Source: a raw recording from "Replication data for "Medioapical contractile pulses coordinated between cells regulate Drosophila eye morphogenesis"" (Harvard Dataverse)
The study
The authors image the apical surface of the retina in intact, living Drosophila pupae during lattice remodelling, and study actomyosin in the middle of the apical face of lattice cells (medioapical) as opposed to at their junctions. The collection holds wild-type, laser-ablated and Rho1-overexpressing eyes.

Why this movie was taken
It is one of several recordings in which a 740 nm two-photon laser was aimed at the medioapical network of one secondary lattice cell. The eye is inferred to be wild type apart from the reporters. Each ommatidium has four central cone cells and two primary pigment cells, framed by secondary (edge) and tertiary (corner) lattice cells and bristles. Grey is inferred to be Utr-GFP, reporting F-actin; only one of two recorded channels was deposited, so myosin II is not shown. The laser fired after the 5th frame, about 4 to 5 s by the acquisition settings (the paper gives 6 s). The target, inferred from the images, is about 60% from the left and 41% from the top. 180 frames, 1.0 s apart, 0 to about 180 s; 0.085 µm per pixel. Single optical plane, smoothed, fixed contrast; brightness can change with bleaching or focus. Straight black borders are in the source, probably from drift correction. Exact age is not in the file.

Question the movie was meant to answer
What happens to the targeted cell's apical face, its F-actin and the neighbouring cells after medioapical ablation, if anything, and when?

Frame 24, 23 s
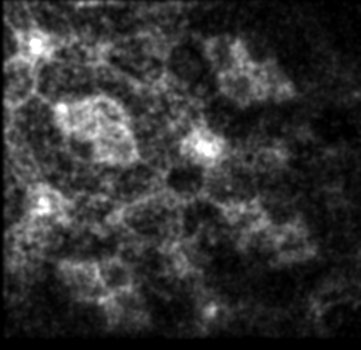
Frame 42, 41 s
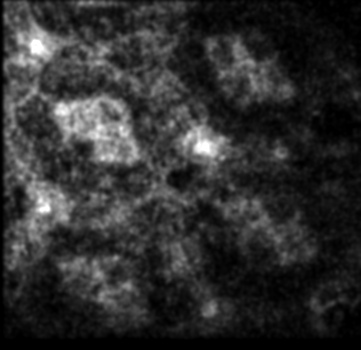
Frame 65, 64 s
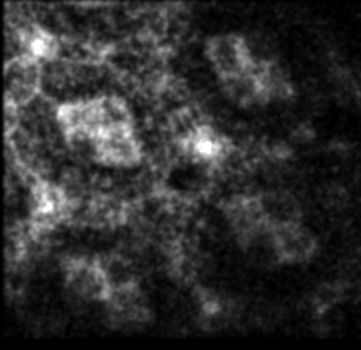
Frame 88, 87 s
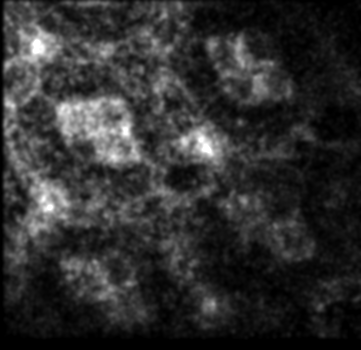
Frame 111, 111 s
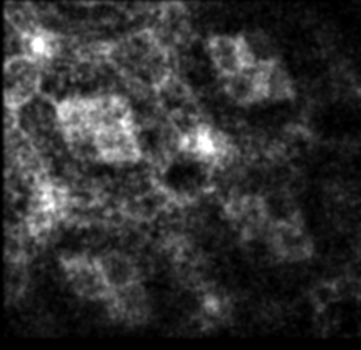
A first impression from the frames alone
Apical F-actin stays cleared for about three minutes, and the gap keeps spreading instead of refilling. The Utr-GFP mesh is present before the shot, opens into a gap within seconds, and is still absent at 180 s, when the gap is largest. It grows in stages: fast to 23 s, flat to 41 s, slow to about 111 s, paused, then a late enlargement. A pulsing cortex would be expected to reassemble on a scale of tens of seconds, so one or more pulses appear to be missed. This is inference: the cut may remove the local ability to nucleate or organise actin (for example Rho activation or membrane integrity), not just the filaments, leaving a face that yields slowly. Cell damage or a displaced apex could look the same.

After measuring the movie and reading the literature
Laser-made hole in cell-surface actin stays open
After a laser pulse hits the surface of one cell in a living fly eye, the actin mesh opens into a hole that does not refill for as long as it is filmed, in all six recordings opened (three minutes in four of them), but only one of the four three-minute holes is still at its widest at the end.

First what could not be tested: there is no membrane or Rho marker, no z-stack and no bleach-only control, so the cause of the hole's persistence is open. The source paper could not be opened.

Lattice cells of the fly retina carry a mesh of actin and myosin across the middle of the apical face. A two-photon shot was aimed at that mesh in one cell, and the question is whether it returns. It does not while filmed. The hole is absent in frames 1-5 and appears from frame 6 at the centre of the strongest local loss. Its core falls from 1.14 of its surround to a mean of 0.26 after frame 30, and no single frame exceeds 0.46. The same holds in 6 of 6 movies, 4 of them 180 s long. None of 2,110 intact patches stayed so dark, so ordinary quiet phases of the mesh do not look like this.

The second claim, that the gap keeps spreading, is narrower. This hole widens from about 2.4 x 1.4 to 3.2 x 2.55 um between frames 19 and 169, with radius growth in both halves. But this is 1 of 4 long movies: the other three peak at about 50-100 s and shrink. The proposed stages are not separable from noise. Surrounding tissue moves outward early, beyond sham sites by frame 61 here and by frame 31 in the other five, whereas movement here from frame 61 to 111 is within noise. So early opening looks like recoil; late spreading here could be slow loss of actin at the edge, or movement too small to measure.

Myosin also falls inside the hole in the 2 movies that record it, slowly in one and not to background in the other. A brighter rim is measured in one movie and only seen by eye in two.

The plainest reading is focal injury to a cortex under tension. Frog medial-apical cuts expand the face (PMC6424563), and fly embryo wounds expand, then contract with a ring (PMC7758051). Bleaching alone is unlikely because of the early outward movement. A locally displaced apex would look similar. Loss of a local actin organiser is possible but has no support here, and the number of missed pulses was not established.

What is left is a repeatable, quantified description with an ordinary explanation available. It would gain interest if a membrane marker showed the surface whole.

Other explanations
1) Apex displaced from the single plane, or a bleb/cytoplasm entering it: fits rounding and darkness in 6/6; no whole-field focus shift, but a local one cannot be excluded; about 20%. 2) Specific loss of local actin-organising signals (Rho, nucleators) in an otherwise intact apex: nothing here tests it; about 12%. 3) Photobleaching only: predicts an instant loss and still edges. Against it, early outward flow and a core that darkens over about 20 s here. For it, in Eye_2_2 and Eye_3_3 the core is dark within a frame or two, and late motion here is within noise; about 5%. 4) Ordinary pulse relaxation: 0 of 2,110 intact patches match; about 1%. Missed pulses: intact patches show autocorrelation minima at about 30-85 s lag, but detrending at a similar scale makes this weak, so a number of missed pulses is not established.

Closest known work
Nearest opened: PMC6424563 (passages read). Same: medial-apical laser ablation with an F-actin probe, and the apical face expands, taken as stored tension. Differs: Xenopus; it measures junction recoil and strain, and the passages read do not follow actin refilling. It also gives 77% FRAP recovery of medial-apical actin. PMC7758051 (passages read): Drosophila embryo cell wounds expand under tension, form an actin ring (measured at 120 s) and contract; same sequence in outline, but a syncytial embryo and 20-um-scale wounds. Also opened: PMC9497110 (only one matching passage returned), PMC3174941 and PMC3997421, recoil after amnioserosa ablation; PMC5443664, ablation of fly eye contacts, not the medial mesh. Left as new relative to what was read: only a quantified 3-minute lack of refilling in pupal lattice cells, which the unread source paper may already contain.

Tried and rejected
Drift and whole-field focus as the cause of widening. Separate growth stages. Late outward flow in this movie: not above sham. Late actin rim in Eye_3_3 and Eye_2_3: by eye only, not supported by ring intensity. Red spot in the Eye_2_3 gap: already bright before the shot. First tracking of Eye_3_3 and Eye_2_3 merged the gap with dark neighbours; repeated with a compact gap. Late falls in Eye_6_2 and Eye_5_2 coincide with whole-frame changes and are not counted as closure. Processing: the movies were smoothed and contrast-fixed before deposit here and I averaged 5-7 frames. Averaging could blur the onset by a few seconds and hide brief flashes, but raw single frames show the gap and single-frame core values stay below 0.46 after frame 30. Fixed contrast and gamma distort ratios, so depths are approximate. A single plane, not a projection, could create an apparent hole if the apex moved locally.

